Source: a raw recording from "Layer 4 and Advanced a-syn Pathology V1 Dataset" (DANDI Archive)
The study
Alpha-synuclein preformed fibrils, which seed Lewy-like aggregates, were injected into mouse primary visual cortex (V1), and neuronal calcium was imaged there in vivo to follow layer 4 activity 3-6 months later and activity at an advanced stage of pathology in a second mouse line.

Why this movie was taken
It is one of many recordings, not selected for its content. Live Scnn1a-Cre:GCaMP8s mouse 1998, 3 months after injection; the file does not say whether it received fibrils or was a control. The run is labelled DG, read as drifting gratings; stimulus times are not stored. Two-photon GCaMP8s, targeted mainly to layer 4 excitatory neurons, brightens when they fire and does not label aggregates. Left: fluorescence, fixed contrast. Right: same field, dF/F above each pixel's 30th percentile in the clip, black 0% to white +70%; fine speckle is noise, embossed edges are tissue motion. Excerpt of raw frames 725-1324 of 1500 (10 Hz), 4 averaged per frame, so 0.4 s apart, 0-59.6 s in clip time. Rigidly aligned and smoothed; bleaching uncorrected. Brief events are blurred by averaging, and decreases below baseline are not shown on the right. Scale not recorded; orientation may be rotated or mirrored.

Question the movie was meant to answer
Which labelled cells, if any, change in calcium signal during the visual stimulation run, when, where, and how much in common?

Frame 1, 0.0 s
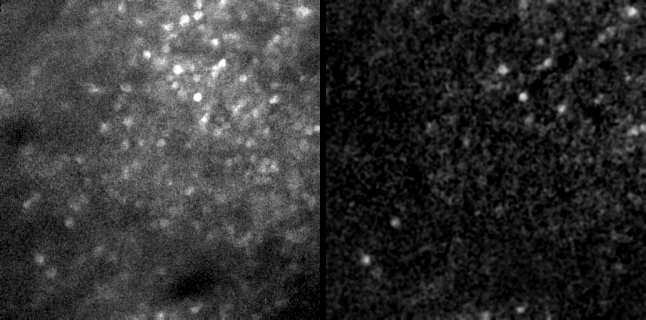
Layer 4 excitatory neurons of the mouse's primary visual cortex are the main labelled cells here; they receive thalamic visual input and pass it to other cortical layers. In mouse V1 generally, many of these neurons prefer particular orientations or directions, so a drifting grating should recruit only a subset, and a change of direction should recruit another. Spiking opens voltage-gated calcium channels, and calcium binding brightens GCaMP8s; the signal then fades as pumps and exchangers clear the calcium. The recording asks which cells respond and how far they respond together. Alpha-synuclein aggregates could disturb that activity by impairing synapses or excitability, but this mouse's treatment is unknown and aggregates are unlabelled.

At the outset the network is sparsely active. Labelled somata crowd one part of the field and thin out elsewhere, where dark patches are probably blood-vessel shadows. Only about a dozen compact, soma-sized spots stand clearly above their own baselines: several within the crowded group, a pair at its flank, and two far away in the sparse region. Many other bright somata show little rise, so their brightness probably reflects indicator level, resting calcium or focus. The active cells are scattered among quiet neighbours, but one frame cannot tell a grating response from spontaneous firing.

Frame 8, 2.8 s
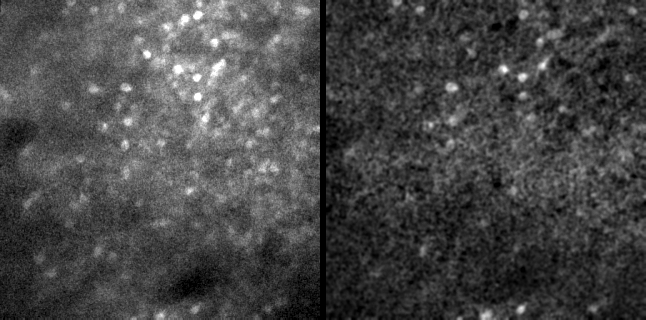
Activity passes from one sparse set of layer 4 neurons to another within about 3 s, rather than the whole population firing together. The distant pair in the sparse region fades to near baseline by about 2.4 s, and two cells in the crowded group decline as their calcium is cleared. A small row of neurons beside that group rises by 0.8 s; its lowest member peaks early and fades, while the top one is still bright now. One crowded-group soma dips and then recovers, and a close neighbour that had been quiet lights up only in the last 0.4–0.8 s. Such staggered timing could reflect different tuning as a grating drifts or changes, or spontaneous firing; without stimulus times these remain open.

The whole field also dims around 1.6–2.0 s and brightens again, even between somata. That could be shared neuropil activity, but tissue movement or a change in light level would also do it, so it is not evidence of synchronous firing.

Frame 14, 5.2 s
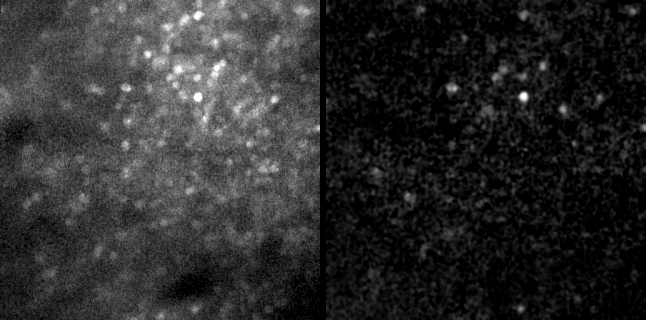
Individual layer 4 neurons keep trading places, and their calcium responses last for very different times. In the crowded group, one soma that had been only weakly raised climbs abruptly at 4.8 s and is the strongest at 5.2 s, just as several neighbours fade: one declines by 3.6 s, while another peaks around 3.2–3.6 s and falls gradually. A cell on the group's far flank appears only at 3.2–3.6 s and is already weakening by 4.4 s, whereas the top cell of the row, strongest at 3.2–3.6 s, stays elevated throughout and is only beginning to fade at 5.2 s. GCaMP8s normally decays within a second or so of a brief burst, so that long plateau probably reflects repeated spiking, and the short transients brief bursts.

The diffuse signal between somata declines with fluctuations from about 2.8 s to 5.2 s. The late-rising soma brightens against this decline, so a shared brightness change cannot explain it; local calcium entry is the likelier cause. Its trigger, grating or spontaneous, remains unknown.

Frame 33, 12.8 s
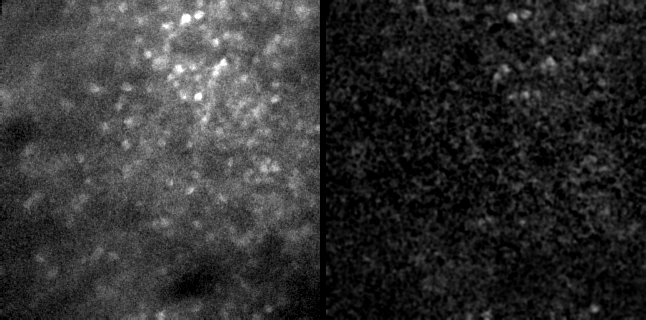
Sparse activity continues to change hands among layer 4 neurons, with no population-wide burst. The soma that dominated at 5.2 s seems to collapse at 6.0–6.4 s, but that coincides with a field-wide dip; against its surroundings it stays raised to about 8 s, so some continued firing is probable. A close crowded-group neighbour is prominent at 7.2–7.6 s, weaker at 8.8 s and strongest at 10.4 s, suggesting renewed firing. A small sparse-tissue neuron gives two brief, similar bursts 4 s apart, peaking at 6.0 s and at 10.0 s, when it is the brightest cell in the field. Two repeats cannot show whether a recurring stimulus drives it. Two other, widely separated cells stand out at 7.6 s and have largely faded by 8.8 s. A flank pair is bright together at 11.6 s and gone by 12.8 s, when a soma at the group's upper edge has risen.

The diffuse signal dips almost everywhere at 5.6–6.4 s and again at 9.2 s, and lifts at 10.4–11.6 s. Neuropil could contribute, but the breadth of the dips also fits altered focus or illumination; shared firing is not shown.

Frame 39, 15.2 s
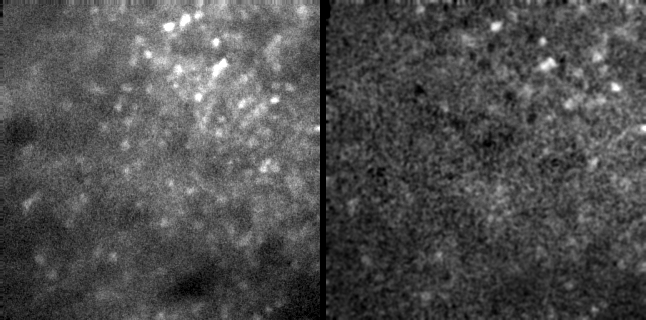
Layer 4 now recruits more neurons in an overlapping sequence, giving the densest activity since the first few seconds, yet the cells still peak at different times. A crowded-group soma rises from 13.2 s, stays bright through 14.4 s and then declines, while a cell near the field's upper edge peaks at 13.6 s and is still raised at 15.2 s. Two neurons in the sparser tissue flash at 14.0–14.4 s and then fade quickly, consistent with brief bursts. One of them is the cell that fired at 6.0 and 10.0 s, so its third burst falls another 4 s later; a recurring visual stimulus becomes a plausible cause. A far-flank cell peaks at 14.4 s. By 14.8 s a new set is bright together: an upper-group soma, an adjoining pair, and two cells toward the far edge, most persisting at 15.2 s. A faint strand leading to the outermost cell could be its active neurite, though tissue motion can also draw such lines.

The background falls at 13.2 s, then climbs to 15.2 s. Neuropil input may contribute, but visible frame shifts at 15.2 s make movement or refocusing a serious alternative. The late cluster could reflect shared visual drive or coincident spontaneous firing.

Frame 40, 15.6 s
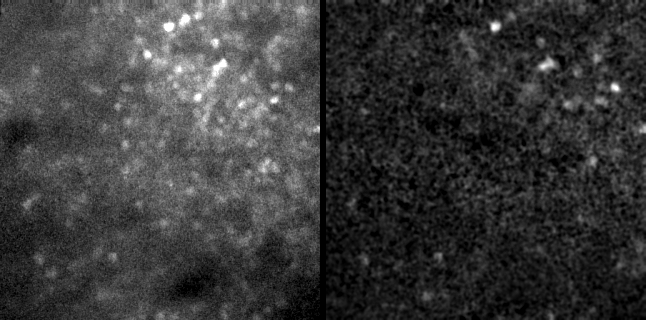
The late-recruited layer 4 neurons hold their calcium while the diffuse signal around them collapses within 0.4 s, so their activity is separable from the field-wide rise that peaked at 15.2 s. The upper-group soma looks slightly stronger, and the adjoining pair and the far-flank cell stay bright, with a few dimmer neighbours still modestly raised. This persistence fits continued firing or calcium not yet cleared after a burst; one 0.4 s step cannot tell them apart. Other cells weaken, including the outermost cell at the field's edge and a small soma just above the pair, though part of their loss may simply be the falling background.

The strand leading to the outermost cell is no longer distinguishable. Calcium in a thin neurite could clear quickly, but it vanishes with the background and the pair's outline shifts beside a dark rim, so movement or refocusing remains likely. Fading neuropil activity could still contribute.

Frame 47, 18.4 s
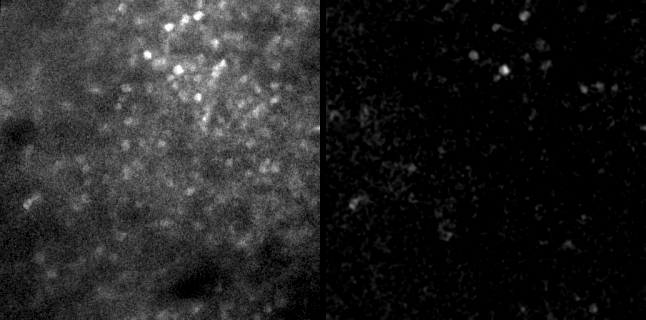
The late-recruited layer 4 ensemble winds down cell by cell while other neurons take over, so its members shared a period of activity but not a common end. The far-flank cell drops by 16.0 s but lingers; the adjoining pair and upper-group soma hold until about 16.8 s, then fade gradually, probably as firing slows and calcium is cleared. A crowded-group soma rises abruptly at 16.4 s, eases slightly by 17.6–18.0 s and is strongest in the field at 18.4 s, so it fires either in two bouts or almost continuously.

Two cells in the sparse tissue are bright together at 17.6–18.0 s and nearly gone by 18.4–18.8 s, and a short row on the far flank is also raised. One of the pair is the neuron that fired at 6.0, 10.0 and 14.0 s; a fourth burst on the same 4 s spacing makes chance timing unlikely and suggests either a repeating stimulus or a regular internal drive.

Diffuse signal falls sharply at 18.4 s, mainly around and beyond the crowded group. The recurring soma brightens against that fall, which favours local calcium entry, although a focus change could contribute to the smaller rises at the group's upper edge.

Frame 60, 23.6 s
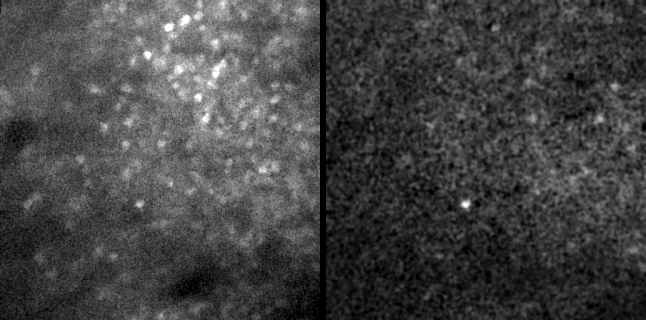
Activity moves out of the crowded group to a few scattered layer 4 neurons, most clearly one isolated soma in the sparser tissue. That cell brightens at 19.6–20.0 s, is nearly lost at 20.8 s, returns by 21.6–22.0 s and is the strongest in the field from 22.8 s to now, which fits two bouts of firing, the second sustained or repeated. A neighbour further out flashes at 22.0 s and is gone by 23.6 s. This is the neuron that fired at 6, 10, 14 and 18 s, so it has now burst five times at 4 s intervals. Such regularity suggests a stimulus cycle of about 4 s, although the stimulus log is missing and an internal rhythm is not excluded. The recurring crowded-group soma declines after 18.4 s, lingers to 22.0 s and then fades, while a flank cell raised at 19.6–20.0 s is prominent again from 22.0 s and is joined by another at 22.8 s.

Diffuse signal bottoms out at 20.8 s, then climbs broadly to 23.6 s. The dip exaggerates the isolated cell's pause only partly, because the cell also falls relative to its surroundings, and the climb hides weak responses. Shared neuropil input could contribute, but focus or light-level changes remain possible; only a few somata clearly outrun the rise.

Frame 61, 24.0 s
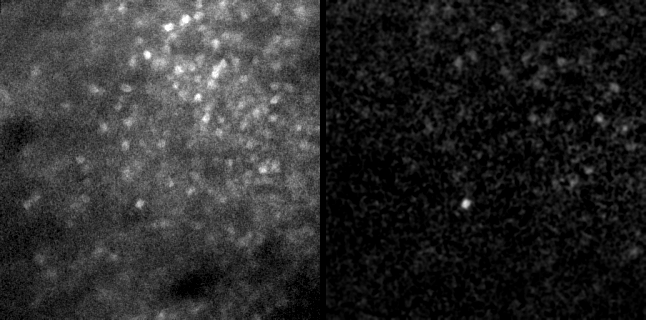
The isolated layer 4 neuron in the sparser tissue keeps its calcium high while the diffuse signal collapses across the field within 0.4 s. Its signal therefore did not depend on the broad rise that ended at 23.6 s. Continued firing or calcium still being cleared would both fit, and one step cannot separate them.

With the haze gone, a few modest far-flank responses stand out. The two flank cells already raised persist, and a small soma beside them is now distinct. Two more somata below them sit where faint patches were already present, so they were probably unmasked rather than newly recruited. A crowded-group soma is also weakly raised. Activity thus remains sparse and unequal, without a population burst.

This repeats the 15.2–15.6 s pattern: diffuse signal falls while selected somata hold. Neuropil calcium could clear this quickly, but a drop this broad also fits a focus or light-level change, so shared input ending is not established.

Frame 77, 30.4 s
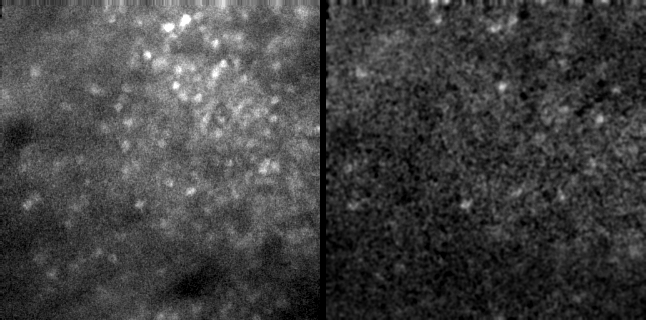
Activity hands over from the isolated sparse-tissue neuron to the crowded layer 4 group, again cell by cell. The isolated cell stays bright until 26.0 s, is faint by 27.2 s and lost by 28.4 s, as expected once firing slows and calcium is cleared. The small sparse-tissue neuron beside it fires a sixth burst at 26.0 s, still 4 s after the last, within a scattered set that has mostly faded by 27.2 s. A far-flank neuron climbs from 24.8 s, peaks near 26.8 s and weakens slowly. A crowded-group soma rises steeply from baseline at 26.4 s, together with one at the group's upper edge, which peaks at 27.2 s and drops back sooner.

At 29.2–29.6 s the diffuse signal sinks almost everywhere below baseline, yet the crowded-group soma stays raised relative to its surroundings, favouring cell-specific calcium. From 30.0 s signal lifts broadly and the isolated cell and another flank cell reappear. They exceed the haze, so renewed firing is likely. The frame edge shows tissue displacement at 30.4 s, which could distort weak rises, but the lift had already begun, so shared neuropil drive is at least as plausible as refocusing.

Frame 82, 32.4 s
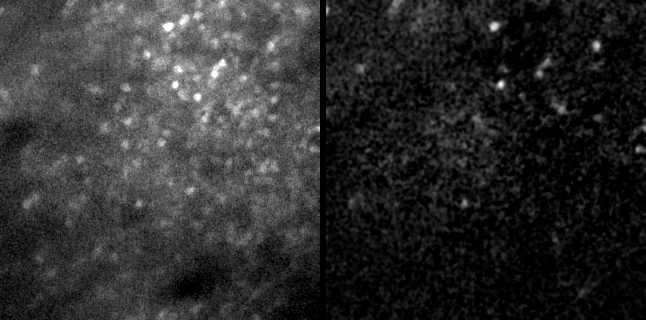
Several layer 4 neurons become active within about a second, forming an overlapping ensemble in and beside the crowded group. The crowded-group soma that rose at 26.4 s has stayed raised relative to its surroundings and is strong again by 31.6–32.0 s, and a neighbouring pair emerges with it; more than 5 s of elevated calcium probably needs repeated spiking. A soma nearer the upper edge climbs through 31.6–32.0 s, when an upper-flank cell and a second close pair also appear. Two cells raised earlier lead this sequence: the isolated sparse-tissue neuron is bright from 30.8 to 31.6 s, and the flank cell peaks at 30.8–31.2 s. Both are weakening by 32.4 s, probably as firing stops and calcium is cleared. The isolated cell's persistence strengthens the case that its return at 30.4 s was renewed firing. Another sparse-tissue soma rises at 31.6 s and peaks at 32.0 s before dropping, which fits a brief burst.

Diffuse signal peaks at 31.6 s, then collapses, especially on the flank, yet the core cells hold. Their calcium is therefore separable from the haze, and a shared visual drive or local recurrent excitation could align them. Without stimulus times, chance overlap remains possible.

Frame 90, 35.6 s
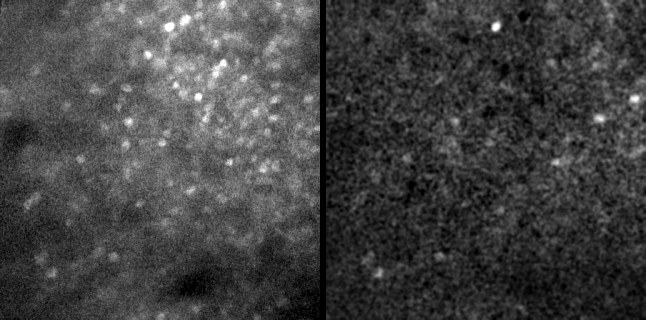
The layer 4 ensemble comes apart over 2–3 s, and other neurons replace it, so its members again shared a start but not an end. The crowded-group soma is strong at 32.8 s and then declines, staying weakly raised to about 35 s, roughly 9 s after it first rose; the pair fades by 34.0 s and the upper-flank cell weakens but lingers, whereas the upper-edge soma stays strong to 35.6 s. Such long elevations probably need repeated spiking.

The flank neuron that peaked at 30.8 s returns abruptly at 34.0 s, peaks at 34.4 s and declines slowly, a second bout less than 4 s after the first. A soma below it brightens by 35.2 s with a short strand alongside, then weakens as the strand largely disappears. Calcium in a neurite could do this, but dim neighbouring cells could also form the line. Another cell at the field's edge lights up only at 35.6 s, when a sparse-tissue soma also strengthens.

Nearly all signal drops at 33.2–33.6 s and recovers by 34.4 s. Mean fluorescence falls almost a fifth below its median, but the contrast of somata and other fine structure falls only about half as far, so dimmer illumination alone does not explain it. A drop in diffuse neuropil calcium fits better; in V1 neuropil is strongly modulated by gratings [PMC5519560]. A small focus change could add to it.

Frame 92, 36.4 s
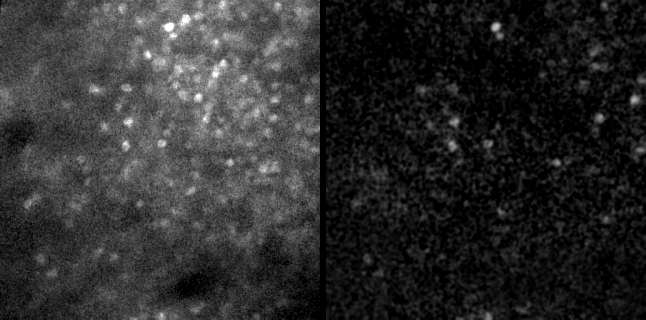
A few layer 4 neurons hold their calcium while the diffuse signal falls away over two successive steps, and a small set beside the crowded group stands out more clearly. The upper-edge soma and two far-flank cells, including the one that lit up at 35.6 s, stay clearly raised but dim slightly; continued firing or incomplete calcium clearance would both fit. The sparse-tissue soma that strengthened at 35.6 s has nearly faded by 36.4 s, as after a brief burst, though the falling haze contributes.

Beside the crowded group, three neighbouring somata become distinct at 36.0–36.4 s. Two of them had already been raised relative to their surroundings since 33–34.5 s and barely change, so the fading haze unmasks them. The third roughly doubles its rise between 35.6 and 36.4 s, which points to new calcium entry. The row is therefore a set with staggered starts, not one joint recruitment. A small soma next to the upper-edge cell also appears at 36.4 s, and many raw somata look crisper; a slight focus shift could do this, but so does the loss of haze itself. Fading neuropil activity is a likely source of that loss.

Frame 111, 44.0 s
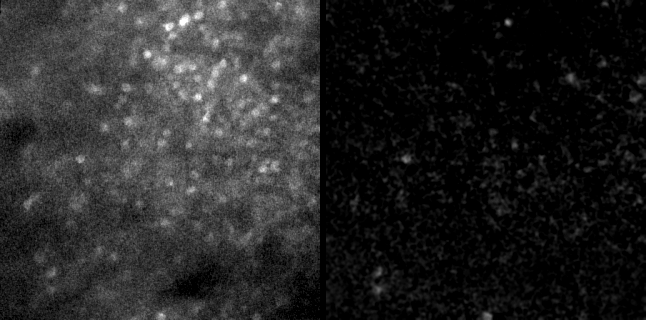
The layer 4 neurons raised at 36.4 s give way to a broad recruitment near 38 s and then to very sparse activity. At the upper edge, the strong soma fades while its immediate neighbour takes over by 37.6 s and stays raised through 44.0 s, weakening late. More than 6 s of elevated calcium probably needs repeated spiking, and this close handover argues against recruitment of neighbouring cells as a unit. Between 37.6 and 39.2 s several otherwise quiet cells in the sparse tissue and along the far flank brighten together, giving the most active cells in over 30 s; most are gone by 40.4 s. The row beside the crowded group is mostly lost by 38.8 s, but one member is distinct again from 40.8 to 42.8 s. A far-flank neuron rises at 38.0 s, peaks near 40.0 s and declines over about 3 s. By 44.0 s, three sparse-tissue somata and one in the crowded group are newly distinct.

Diffuse signal rises at 38.4–38.8 s by about a sixth in the tissue beyond the crowded group while hardly changing on the opposite side. A light-level change would not be so local, so regional neuropil and cell activity is likelier. Signal then drops almost everywhere at 41.2–41.6 s; fine structure loses less than the mean, which fits ebbing neuropil calcium better than dimmer light.

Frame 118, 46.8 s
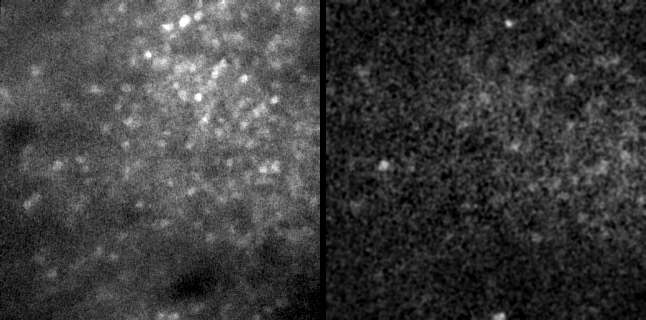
Layer 4 activity resumes in only a few neurons after a field-wide dip. Nearly all signal sinks below baseline between 44.4 and 45.2 s, deepest at 45.2 s. The upper-edge cell stays faintly raised through it, strengthens again by 46.0 s and holds to 46.8 s, so its weakening at 44.0 s was not the end of its response; renewed or continued firing is likely. Of the sparse-tissue somata seen at 44.0 s, one fades, while another returns at 45.2 s, peaks at 45.6 s and is gone within a second.

A crowded-group soma also stands out at 45.2–45.6 s, weakens at 46.0 s and is lost by 46.8 s, consistent with a brief burst. A sparse-tissue neuron near the faded cell appears abruptly at 46.0 s and persists, with a cell at the field's edge, rising from 45.6 s, also strong from then on. Both far exceed their surroundings, so local calcium entry is likely, and their close onsets could reflect common drive or chance.

The diffuse signal climbs to 46.8 s, mainly over the crowded group and far flank. This unevenness favours neuropil input over a light-level change, though focus remains possible, and the faint patches within the haze are not secure cell responses.

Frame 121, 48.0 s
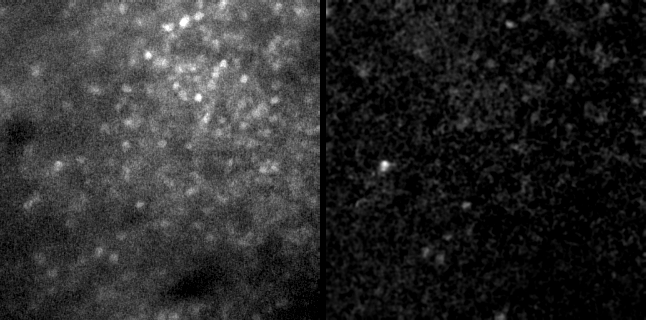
One sparse-tissue layer 4 neuron keeps gaining calcium while the other cells raised at 46.8 s wind down. It strengthens from 47.2 s, looks strongest around 47.6 s and is still the brightest at 48.0 s, about 2 s after its abrupt onset, so sustained or repeated spiking is likelier than one brief burst. The field-edge cell that began near the same time weakens from 47.2 s and is faint by 48.0 s. Any common drive therefore did not hold them together. The upper-edge cell also dims but remains visible, ending its long, fluctuating response gradually.

Diffuse signal fades first on the far flank and then collapses almost everywhere by 48.0 s, taking the flank's faint patches with it, which supports not counting them as cell responses. Against that fall, a small soma and a close pair in the sparse tissue become distinct from 47.6 s. The small soma is the isolated neuron that dominated at 22.8–26.0 s; it has been weakly raised since about 45.6 s, so here it is mainly unmasked. Tissue displacement at 47.2 s leaves a focus change possible for the pair; fading neuropil activity could explain the haze.

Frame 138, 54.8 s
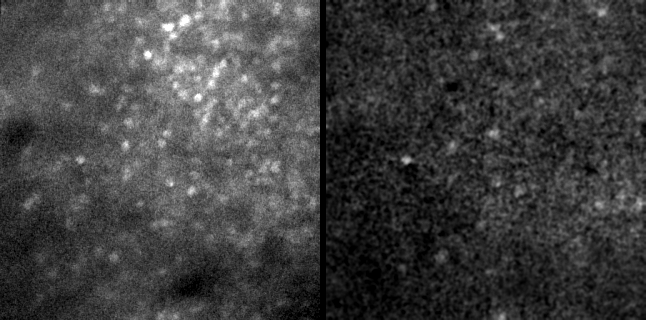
Layer 4 activity leaves the sparse-tissue neuron that dominated at 48.0 s and moves to small, changing sets in and below the crowded group. That neuron is weaker by 48.4–49.2 s, strengthens once more at 50.0 s and is lost to view by 50.4 s, as expected once firing slows and calcium is cleared. By then a soma below the group stands out; it peaks at 50.8 s, persists at 51.2 s beside a dimmer neighbour, and weakens by 51.6–52.4 s. A crowded-group soma is prominent at 51.2 s and fades within a second or so, consistent with a brief burst, so even overlapping cells differ in duration.

Another sparse-tissue neuron, the one that flashed at 32.0 s, is distinct at 52.4 s and stronger at 54.8 s, suggesting renewed or continued firing across the intervening dip. At 53.2–53.6 s signal falls below baseline almost everywhere and no cell stands out, although raw somata remain visible; it then lifts broadly by 54.8 s. Somata lose contrast here almost as much as the mean falls, so a quiet spell, a light-level change and a focus change cannot be separated. Dark embossed spots at 54.8 s also indicate tissue displacement, so the faint far-flank patches are not secure responses.

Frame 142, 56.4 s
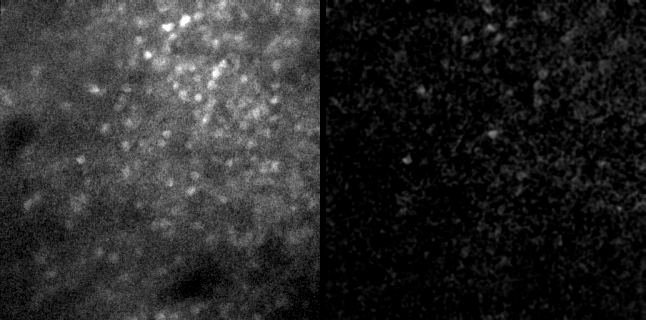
A few layer 4 neurons hold their calcium, on different schedules, while the diffuse signal drains away over more than a second. The sparse-tissue neuron that was strongest at 54.8 s stays bright at 55.2 s, then declines gradually but is still visible at 56.4 s, as expected if firing slows while calcium is cleared. A soma just below the crowded group becomes more distinct through 55.6–56.0 s as the haze falls, then dims slightly. This favours cell-specific calcium entry, probably from continued or renewed spiking. The crowded-group soma that burst at 51.2 s brightens again at 54.8–55.6 s and is much weaker by 56.0 s, a second brief burst about 4 s after the first.

The far-flank patches shift between frames and mostly vanish with the haze, so they remain insecure as responses. Another sparse-tissue soma emerges at 56.4 s, but many raw somata look crisper then, so refocusing could contribute to both its rise and the haze's loss. Waning neuropil activity is an alternative for the latter.

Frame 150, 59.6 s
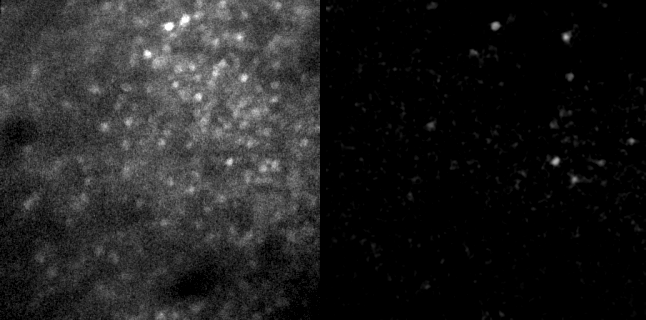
The recording ends with one more overlapping but sparse layer 4 ensemble, built partly from neurons seen active before. The cells raised at 56.4 s fade by about 57.6–58.0 s. By then the sparse-tissue neuron that led at 46–50 s stands out again; it holds to 58.0 s and is nearly lost by 59.2 s, as after a short burst. Beside the crowded group, the soma that brightened at 35.2 s appears weakly at 57.6 s, jumps to the strongest in the field at 58.4 s and declines slowly. The upper-edge cell that was strong at 35.6 s and an upper-flank cell strengthen over the same second and persist to the end, while a field-edge cell emerges at 58.0 s and weakens sooner.

The diffuse signal lifts until 58.4 s and collapses by 59.2 s, yet these somata hold, so their calcium is probably cell-specific; waning neuropil or a focus or light-level change could explain the haze.

Over the minute, scattered neurons overlapped briefly but rarely shared a full time course. Yet one sparse-tissue neuron burst six times at 4 s intervals, at 6, 10, 14, 18, 22 and 26 s, many other cells carry a weaker 4 s component with differing phase, and the haze fluctuates at the same period. A visual cycle of about 4 s is the likeliest common cause. Without stimulus times or known treatment, neither grating tuning nor an effect of pathology can be inferred.

